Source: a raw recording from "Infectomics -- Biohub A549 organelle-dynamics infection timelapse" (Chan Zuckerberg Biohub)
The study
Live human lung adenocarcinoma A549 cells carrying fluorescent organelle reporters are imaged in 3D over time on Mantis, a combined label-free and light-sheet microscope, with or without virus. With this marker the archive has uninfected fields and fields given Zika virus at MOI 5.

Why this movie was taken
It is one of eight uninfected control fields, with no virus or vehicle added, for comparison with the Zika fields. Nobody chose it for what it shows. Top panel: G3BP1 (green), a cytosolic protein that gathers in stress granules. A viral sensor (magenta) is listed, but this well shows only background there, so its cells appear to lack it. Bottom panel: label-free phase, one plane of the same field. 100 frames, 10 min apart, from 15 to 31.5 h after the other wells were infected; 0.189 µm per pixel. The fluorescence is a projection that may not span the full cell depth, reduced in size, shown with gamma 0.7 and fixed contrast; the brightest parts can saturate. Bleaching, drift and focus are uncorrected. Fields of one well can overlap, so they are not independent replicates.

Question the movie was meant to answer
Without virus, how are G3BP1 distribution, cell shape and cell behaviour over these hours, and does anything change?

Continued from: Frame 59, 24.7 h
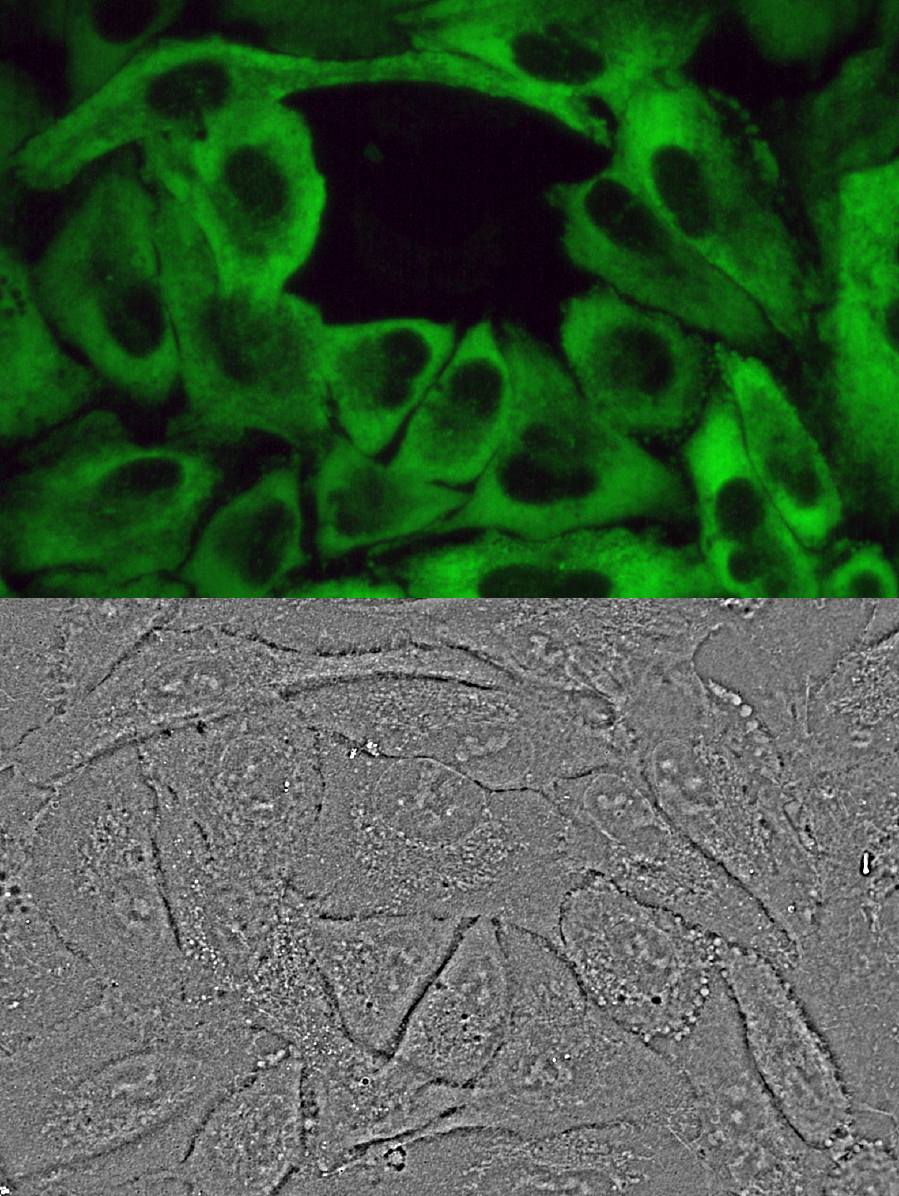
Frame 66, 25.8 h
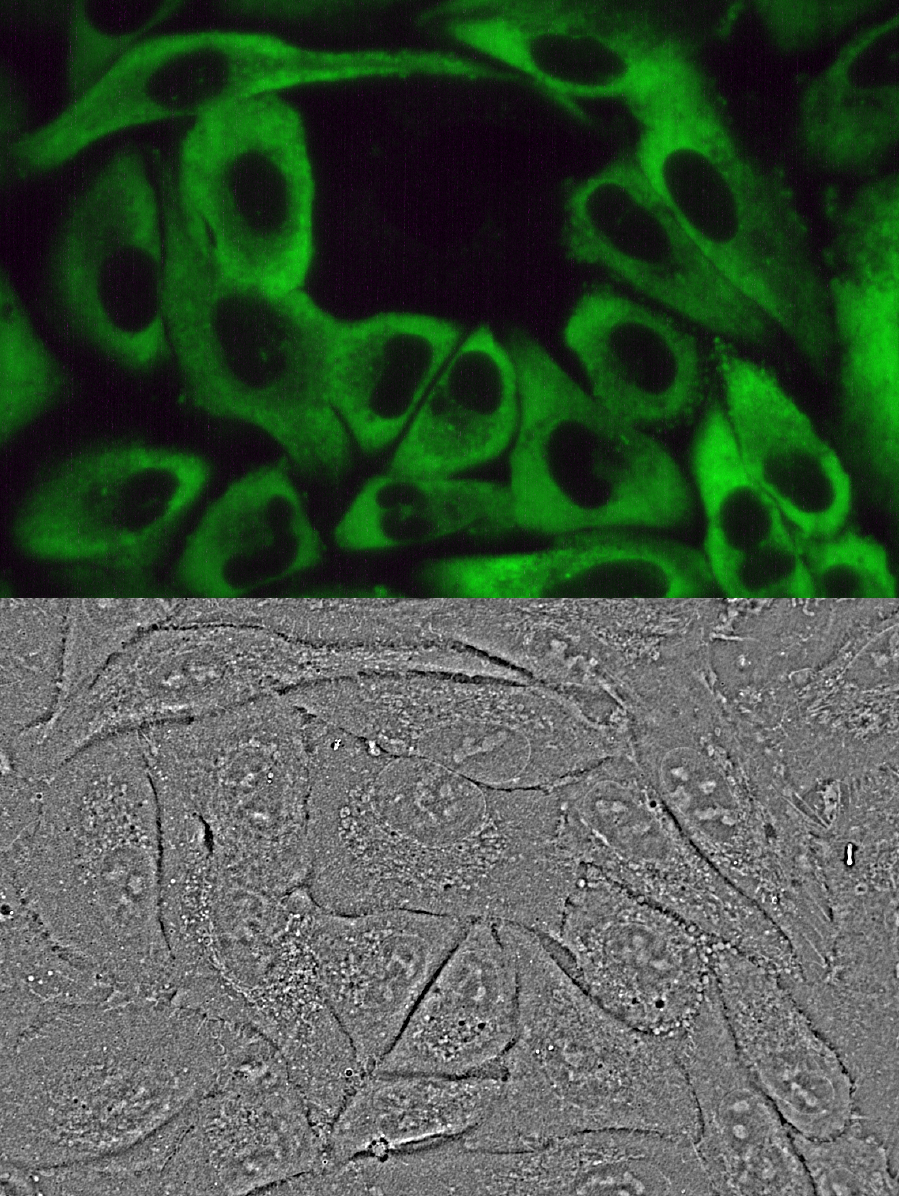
The layer is in interphase: no cell rounds up, and the newest daughters finish rebuilding their nuclei. Beside the bright bilobed-nucleus cell, the upper daughter's nucleus becomes a compact, well-defined G3BP1-poor oval near one end, consistent with restored nuclear exclusion, though a shift in imaged depth probably sharpens nuclei generally. The pair born at 24.0 h beside the lower-left cell lags in shape: one keeps a C-shaped nucleus, and the other's curves around a G3BP1-containing centre, both perhaps still folded after division. These sisters have drawn apart, and a neighbour extends a tapered process toward the gap between them.

The broad cell's wide, bean-shaped nucleus becomes a more upright oval with a side notch, mostly after 25.3 h. Its small second area comes and goes, again favouring a folded lobe. Phase now clearly outlines a separate cell around the upper low-expressing nucleus, strengthening the two-cell reading. The lower-left cell's focus, faint around 24.5 to 25.0 h, is distinct again. Cytoplasmic puncta otherwise remain few and small amid dispersed G3BP1, with no evident stress-granule response.

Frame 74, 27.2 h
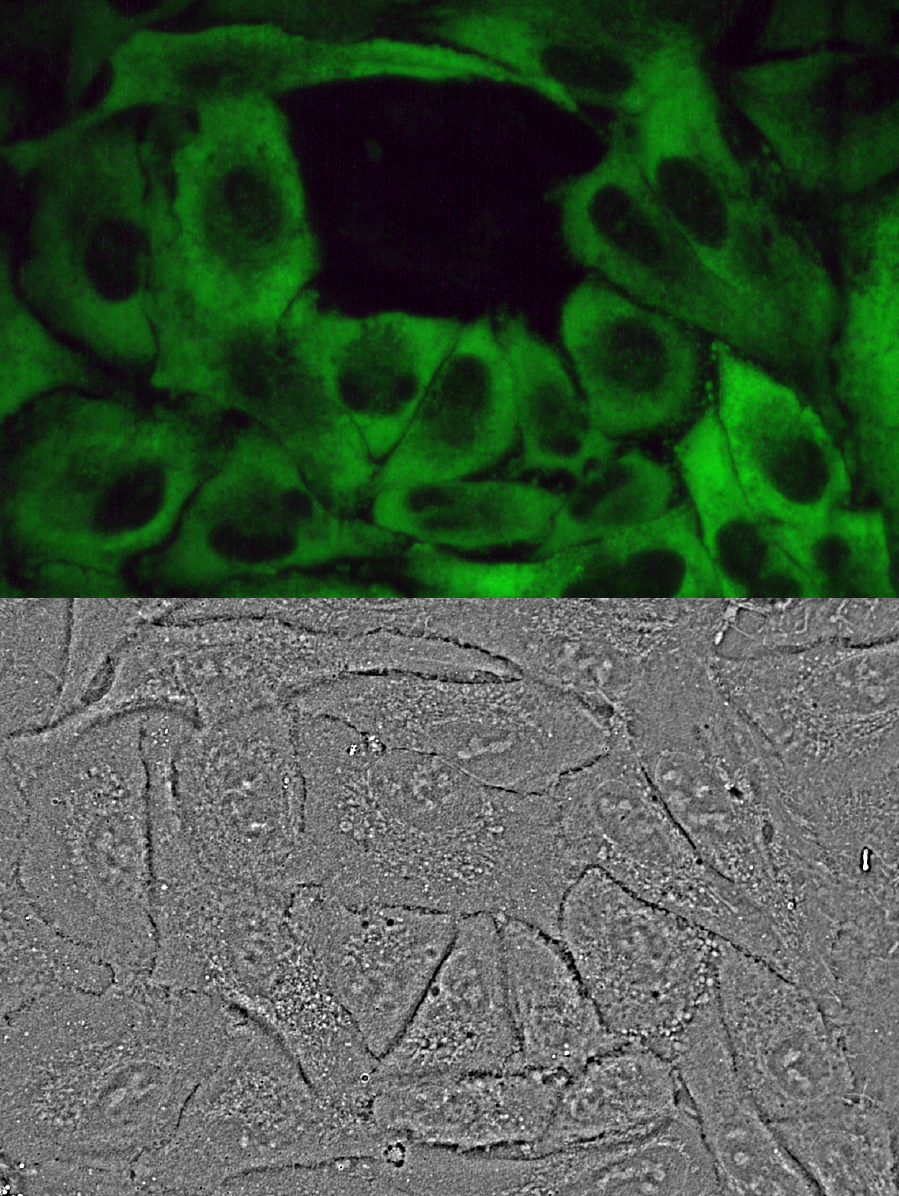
The broad cell with the notched nucleus has divided, so that notch did not prevent mitosis. At 25.8 h it is flat with a clear G3BP1-poor nucleus. By 26.0 h G3BP1 fills that space, fitting envelope breakdown, while the cell remains triangular, so full rounding follows nuclear change. It is a sphere by 26.3 h, with a faint G3BP1-poor line probably marking chromosomes, is indented as if furrowing at 26.5 h, and has split by 26.7 h. The daughters then respread apart: the upper wedges between the curved-nucleus and crescent-nucleus cells, while the lower spreads away from it. Both regain small, faint G3BP1-poor nuclei, leaving narrow gaps crossed by G3BP1-positive strands, perhaps remnants of their connection or of adhesions.

Nearby, the triangular daughter's nucleus turns from upright to crosswise and indents around a granular G3BP1-containing patch, probably the centrosome-Golgi region. The right-hand daughter of the 24.0 h division lengthens beneath, its nucleus stretching with it.

Many nuclei look less empty of G3BP1, but phase still shows them, so a shift in imaged depth is likelier than nuclear entry. No stress-granule response appears.

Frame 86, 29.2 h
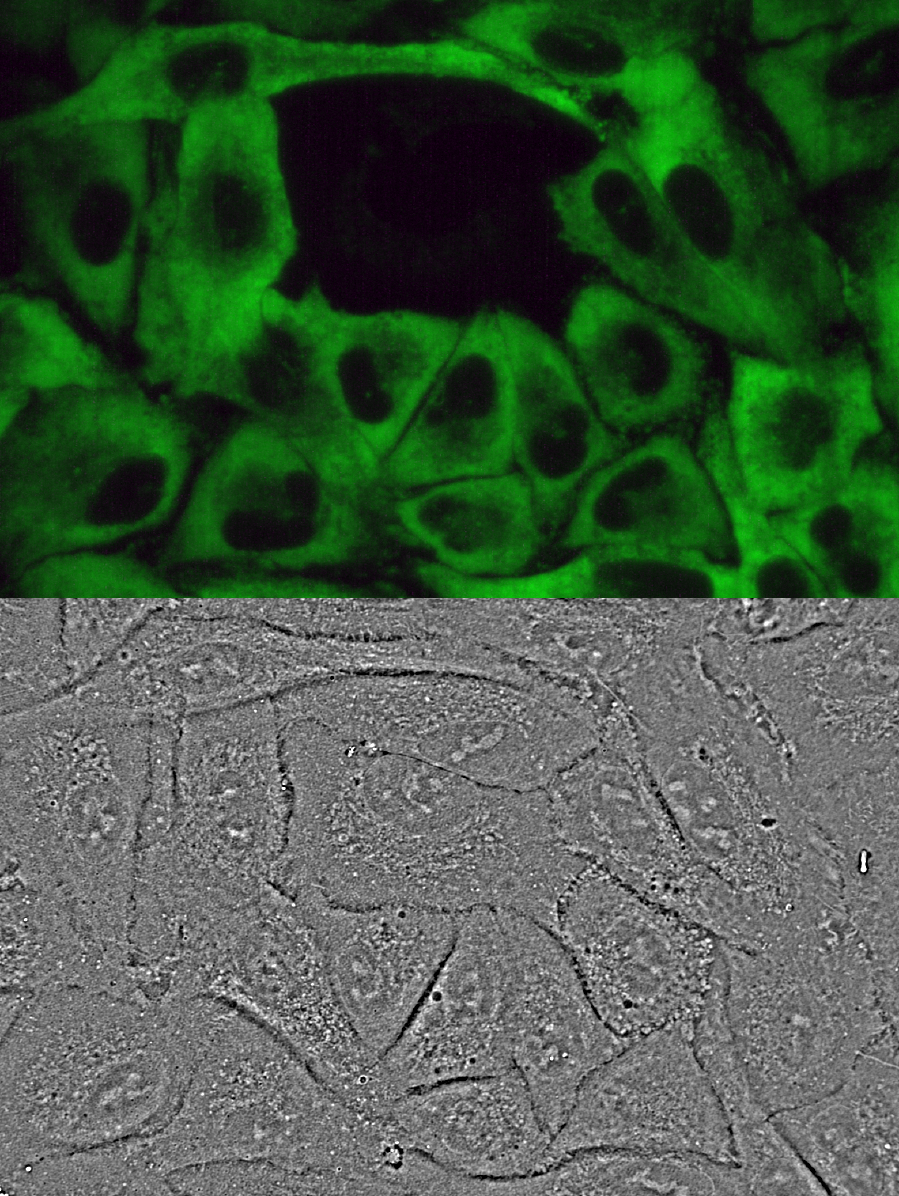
The broad cell's daughters are settling into interphase, and they remodel in turn. The lower daughter nearly met the elongated cell beside it, then drew in its tip and compacted by 28.2 h, opening a gap edged by small G3BP1-positive bodies and thin fibres, probably retraction remnants; it then spread again as a flat triangle. Its upper sister, wedged between older cells, pushed a tip down into that gap by 28.5 h and largely filled it afterward with its neighbours, probably by actin-driven spreading into free substrate. The elongated cell, a daughter of the 24.0 h division, shortened and became compact.

The lower sister's small G3BP1-poor area became a large, notched nucleus, mostly after 28.5 h, and the upper sister's two apparently separate areas drew together into one notched nucleus. Both fit post-mitotic swelling and unfolding, and again favour lobed nuclei. The bright cell at the right withdraws its upper tip and extends a ragged margin sideways, shifting its protrusive front.

At the left edge a rounded, blebbing cell is partly visible at 28.2 to 28.5 h, then flattens into the field; it was probably dividing, but most of it lay outside the view. No other mitosis appears, and G3BP1 remains dispersed without evident stress granules. Sharper nuclear voids elsewhere mainly reflect imaged depth.

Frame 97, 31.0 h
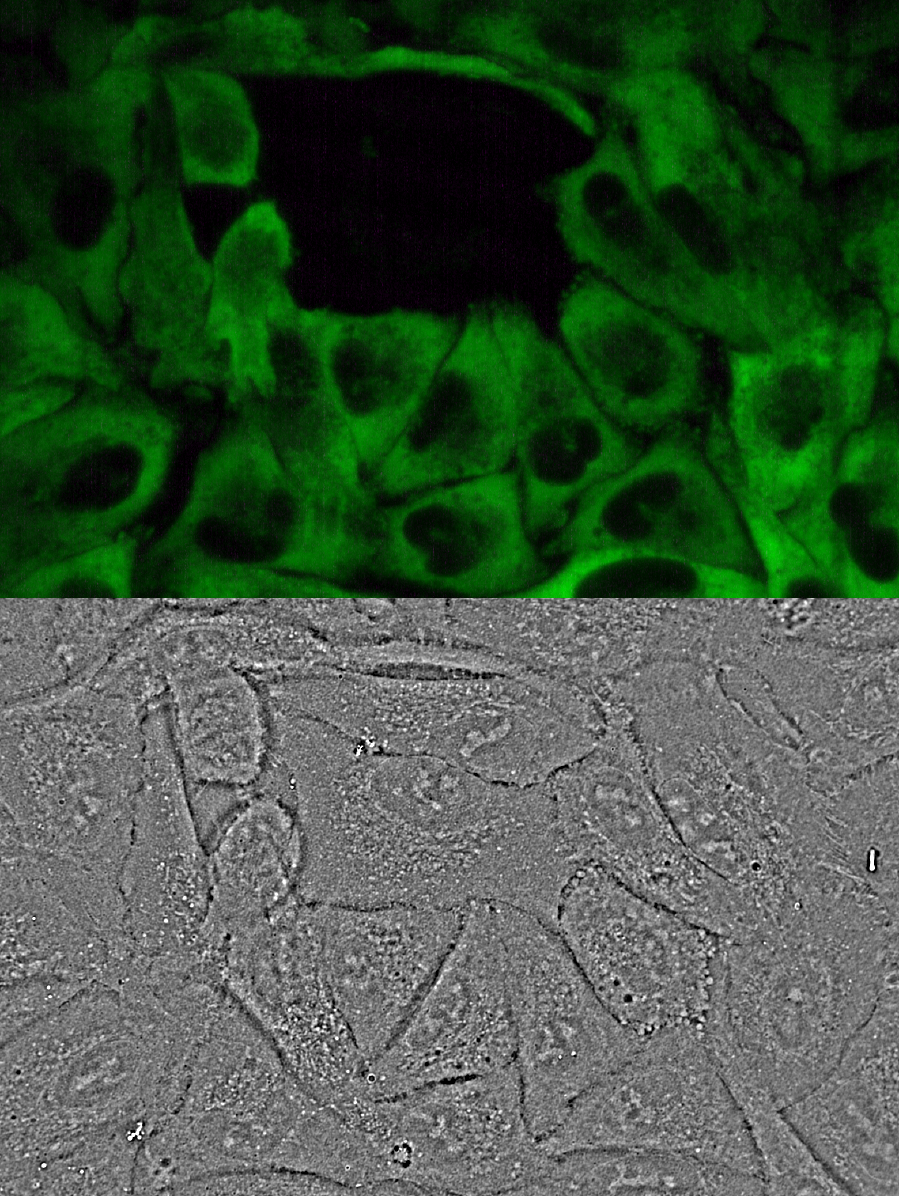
Another cell divides, the one against the left edge of the low-expressing pair. At 29.5 h it is flat with a G3BP1-poor nucleus; by 29.8 h it has contracted into a lens and the void has filled, fitting envelope breakdown. At 30.0 h a faint G3BP1-poor bar, probably the metaphase plate, crosses its long axis, and by 30.3 h two round daughters have separated along that axis. Incomplete rounding between neighbours may have helped align the spindle with cell length. The daughters then respread apart, exposing a gap: the upper becomes squarer, while the lower sends a finger-edged process toward, and apparently over or under, its neighbour, probably using actin protrusion. A thin strand still joins them in phase from 30.8 h, probably the intercellular bridge. Their nuclear exclusion is only faintly returning at 31.0 h.

The compact daughter of the 24.0 h division broadens, and its curved nucleus, indistinct for some hours, shows again as a clear kidney shape. The gap beside the lower-left cell has widened, suggesting weaker contact there. General dimming may reflect imaged depth or bleaching; G3BP1 remains dispersed, without evident stress granules.

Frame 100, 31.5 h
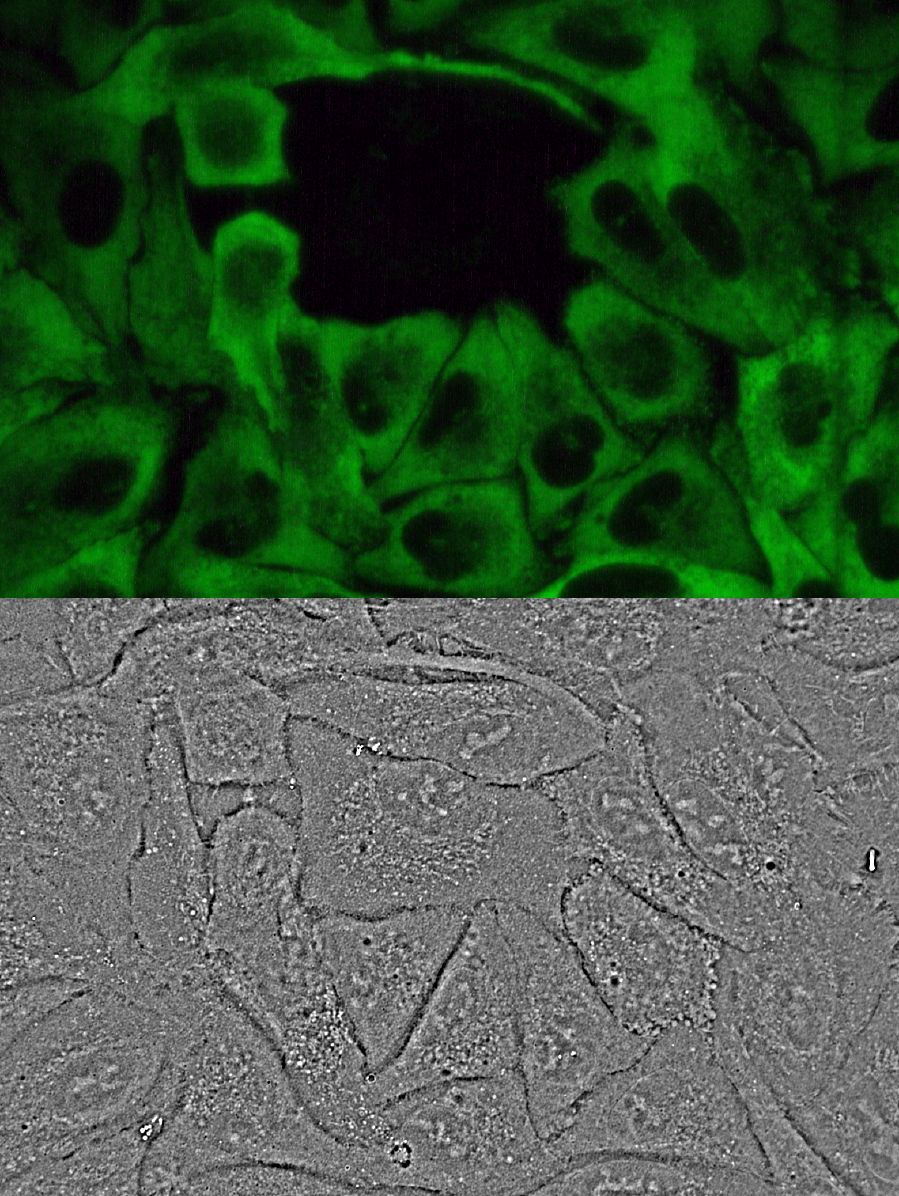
The newest daughters are still respreading, with their return to interphase incomplete. The upper one becomes a flat quadrilateral with slightly concave sides, suggesting tension between adhesive corners. The lower one broadens into a dome toward its sister, while its finger-edged process shortens, narrows by 31.3 h and then reaches out again as a single tapered tail along its neighbour. That fits a branched protrusion being consolidated by actin and adhesion turnover. In phase, a thin strand with a small body spans the gap between the sisters, perhaps an intercellular bridge and midbody awaiting abscission, though an adhesion remnant is possible. Their nuclei exclude G3BP1 only partly, over an hour after dividing, although cell thickness may blur the voids.

Peripheral cells look brighter and their nuclei clearer, so the earlier dimming was at least partly imaged depth rather than bleaching alone.

No new mitosis begins. Across the movie, these uninfected cells divided at least nine times and kept remodelling their shapes, while G3BP1 stayed dispersed with no evident stress-granule response.

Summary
G3BP1 stays dispersed in the cytosol of unstressed cells and is kept out of interphase nuclei. It enters the nuclear space only when the envelope probably breaks down at mitosis. These A549 cells cycled between flat, crawling interphase and mitosis, completing at least nine divisions. Four fell between 15.2 and 16.8 h. After a pause, others divided around 20.0, 23.7, 24.0, 26.7 and 30.3 h; a probable tenth, near 28.3 h, lay mostly outside the field. No daughter born in view was seen to divide again.

Typically the cell pulled in its margin, sometimes leaving retraction fibres, while G3BP1 filled the nuclear void. A G3BP1-poor bar, probably the metaphase plate, was sometimes visible. Loss of the void to division took roughly 10 to 50 minutes. Daughters often blebbed, then respread, and G3BP1-poor nuclei usually returned within 10 to 40 minutes, enlarging and often unfolding over the following hours. The last pair, still regaining exclusion at 31.5 h, was slower.

Between divisions, cells extended and withdrew edges, filling gaps as daughters spread. One bright multinucleate cell repeatedly ruffled and took up probable macropinosomes. No cell visibly died.

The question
The movie answers this largely. G3BP1 stayed diffuse and cytoplasmic, with no evident stress-granule response; 16.8, 21.3, 24.7 and 31.5 h show this best. Strong foci stayed at one to nine across the field at the times counted, without a rise. Mitosis was the only clear cause of redistribution. Shape and behaviour changed continually through division, spreading and migration, and the field became more crowded with smaller cells, most clearly comparing 15.0 with 31.5 h.

In one Zika field of the same experiment, some cells show many scattered bright G3BP1 foci from about 22 h, up to 34 by the same count, so the reporter can gather into foci that this imaging resolves. Whether those are canonical stress granules, and what Zika does overall, one field cannot say. Smaller granules could be missed, especially in the blurred 15.0 h frame. Shifts in imaged depth and possible bleaching prevent a firm statement about G3BP1 level.

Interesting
1. Two adjacent central cells kept almost no G3BP1 signal, and neither visibly divided. They may be sisters with a silenced or absent reporter. The low signal is certain; kinship and any link to division are guesses. G3BP1 immunostaining and lineage tracking across more fields would test this.

2. Solitary G3BP1 foci persisted near some nuclei. In one daughter of the first division, later the broad lower-left cell, a focus can be followed from about 16.7 to 29 h, fading at times; the angular daughter kept one for about five hours. Similar single foci appear in another uninfected field. They could mark a centrosome-region structure or a small RNA granule. Persistence is secure, identity is not. Co-staining for pericentrin, TIA1 and poly(A) RNA, plus cycloheximide, which dissolves stress granules, would help.

3. Sisters recovered from mitosis unequally. One kept knobbly edges for over an hour and a nucleus curved around a probable centrosome-Golgi patch, and beads still fringe that cell at 31.5 h. Unequal adhesion or cortical contractility is plausible. The difference is clear, its cause uncertain. Imaging paxillin, myosin II, lamin and centrosomes, with mild ROCK inhibition after division, could separate these.

